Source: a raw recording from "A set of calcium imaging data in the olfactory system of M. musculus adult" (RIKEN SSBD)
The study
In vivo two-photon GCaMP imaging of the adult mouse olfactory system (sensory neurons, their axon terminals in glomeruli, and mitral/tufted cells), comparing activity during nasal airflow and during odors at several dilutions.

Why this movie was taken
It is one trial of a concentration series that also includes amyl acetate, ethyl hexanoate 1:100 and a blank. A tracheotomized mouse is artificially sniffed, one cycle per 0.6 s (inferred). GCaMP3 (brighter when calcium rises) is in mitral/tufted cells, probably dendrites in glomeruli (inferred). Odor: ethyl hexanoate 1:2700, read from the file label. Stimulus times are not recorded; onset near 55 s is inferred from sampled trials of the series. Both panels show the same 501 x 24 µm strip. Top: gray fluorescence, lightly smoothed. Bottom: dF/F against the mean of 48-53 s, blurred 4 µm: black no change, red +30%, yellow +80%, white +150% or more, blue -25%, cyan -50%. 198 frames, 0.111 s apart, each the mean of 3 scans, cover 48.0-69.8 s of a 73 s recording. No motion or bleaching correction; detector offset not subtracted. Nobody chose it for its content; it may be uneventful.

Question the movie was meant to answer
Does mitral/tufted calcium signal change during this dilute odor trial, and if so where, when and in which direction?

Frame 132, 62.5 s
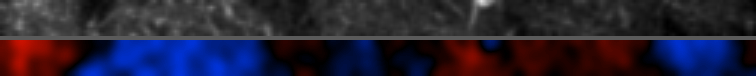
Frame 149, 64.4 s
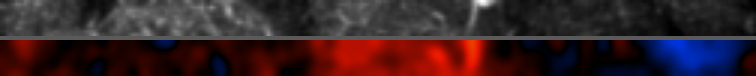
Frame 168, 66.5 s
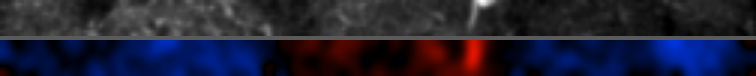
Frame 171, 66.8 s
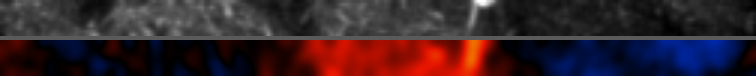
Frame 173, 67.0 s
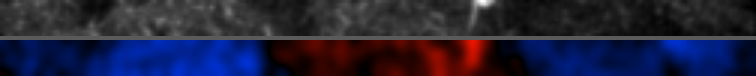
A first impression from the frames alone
The excited glomerulus falls silent after odor, then regains sniff responses much larger than before odor. Tufts lose their elevation by 62.2 s and reach about 6% below the mean at 62.8-62.9 s. Peaks then grow over successive sniffs to about 5, 10 and 20% and stay at 17-26% to the end, against swings of only 3-4% before odor. Residual odor that simply decayed should not give a gap followed by growth. A brief post-odor inhibition or refractoriness over lingering drive, or a lasting gain increase for airflow input, would fit better. The blank does not show it, while other odor trials show late elevation.

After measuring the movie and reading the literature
Glomerulus pauses, then responds again, after odor
After one dilute odor trial, an excited glomerulus dropped to about its resting level for one to two seconds and then became active again with each sniff for at least five seconds; a late return, without that clear pause, also followed the three other odor trials of the same mouse but not its one no-odor trial.

What caused the late activity cannot be tested here: there is no odor trace, no sensory-terminal signal, no clean-air or sniff-stop trial, and no repeat of this dilution.

What is seen is solid but narrow. In this trial the glomerulus beside the bright cell body is excited from about 55 to 61.5 s, falls within a second to about its resting level, and becomes active again with each sniff over the next three seconds. In the colour panel it reaches -7%, then peaks at about 5, 10, 20, 24 and 26%. Sniff swing is 3.8% before odor, 4.0% in the gap and 8.0% late; the linearised gray panel gives the same ratio. One-cycle means show the dip and rise, so frame averaging did not make them. The dendrite never goes below its baseline, the gap is not silent, and growth ends near 66 s.

Late return of this unit follows 4 of 4 odor trials and 0 of 1 blank, in one mouse. The pause after sustained excitation occurs in 1 of 4; in the other three the unit was already low during odor. The return is not exclusive to the unit: after ethyl hexanoate 1:100 several other regions also stay high, whereas after this dilute trial neighbouring regions to the right are below baseline.

I favour lingering odor driving a sensitive glomerulus whose output is at first held down by sensory adaptation or bulbar inhibition, at about 50%. The later return after the stronger ethyl hexanoate (66.8 against 64.2 s) supports this, but amyl acetate shows no such delay (62.9 and 63.0 s). The resemblance of late and odor-evoked images is only weak support after amyl acetate, where baseline brightness predicts the late image almost as well. As the reader said, decay alone does not explain the gap. Sniff phase is split: in 3 of 4 odor trials, including this one, late phase is near pre-odor, as a gain for airflow predicts; after ethyl hexanoate 1:100 it is shifted 159 degrees while other regions shift 51 degrees or less. A circuit afterimage (about 28%) is the main rival, because glomeruli to the left change in opposite directions during the gap.

The record has no paper text and the likely paper, Iwata and colleagues 2017, could not be read. The nearest paper opened, PMC3578271, describes transient offset responses of juxtaglomerular cells. A 2013 paper with 'odor afterimage' in its title could not be opened and may already cover late activity. What is left is one example of pause followed by sniff-by-sniff return in a mitral/tufted unit: a new case of a known kind, with its mechanism open.

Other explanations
1. Circuit off-response or afterimage without residual odor (disinhibition, feedback, rebound): about 28%. For: in the gap the left glomerulus is +9% in mean while glomerulus 120-260 reaches -40%, so units change in opposite directions at offset; no concentration delay for amyl acetate. Against: lasts over 5 s, sniff by sniff; delay differs for the ethyl hexanoate pair.
2. Lasting gain increase for airflow input: about 15%. For: phase near pre-odor in 3 of 4 odor trials; swing 2.2-3.9 times pre in 4 of 4. Against: mean rises as well; Ehx 1:100 shifts 159 degrees; within the gap swing is only pre-odor size.
3. Flow or valve change at offset: below 5%. The blank contains a possible valve or flow effect (left glomeruli +8-9%, x 675-725 -29% at 56.5-61.5 s) but no tuft change. It does mean that the odor period also includes a non-odor change.
4. Motion, focus, bleaching, display: below 3%.

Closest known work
Nearest opened: PMC3578271 (passages): juxtaglomerular OFF calcium responses locked to odor offset. Same: calcium rise after offset in the glomerular layer. Differs: juxtaglomerular cells, transient; the passages read show no excitation-pause-return and no sniff-by-sniff regrowth. That sequence, in one mitral/tufted unit, is what is left as new, and it rests on 1 of 4 odor trials.
Also opened: PMC8059884 (passages): glutamate input to mitral/tufted dendrites shows slow returns after offset, adapting, facilitating and biphasic patterns. PMC8474650 (passages): mitral/tufted adaptation; cites partial recovery of sensory input over 6 s. PMC5719977, PMC3610170, PMC4672005, PMC4219419, PMC12236928, PMC5890244 (passages): no match in passages read.
Not opened: Patterson, Lagier, Carleton 2013 PNAS (PMC3761593, not open), whose title says bulb odor representations persist as an odor afterimage; it may already cover the late activity. PMC6397952: abstract only, concentration-change cells.

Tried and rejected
Whole-strip registration failed in odor frames (false jumps of 47 um); local registration used. First frequency fit printed only warnings, redone. Phase as a test between airflow gain and odor drive: split, 3 of 4 for airflow phase, 1 of 4 against. Concentration-dependent delay: holds for ethyl hexanoate, fails for amyl acetate. 'Return only in this unit': rejected, since haze at x 275-295 is +76% late after Ehx 1:100 and +40% after Aa 1:100, and after Ehx 1:100 x 5-75 is +30% and x 540-650 +22%. Colour-panel swing is usable only in this movie and the blank; it is near or beyond the decoding limit elsewhere. Rejected as wording: 'silent', 'growth to the end', plain decay as sufficient.

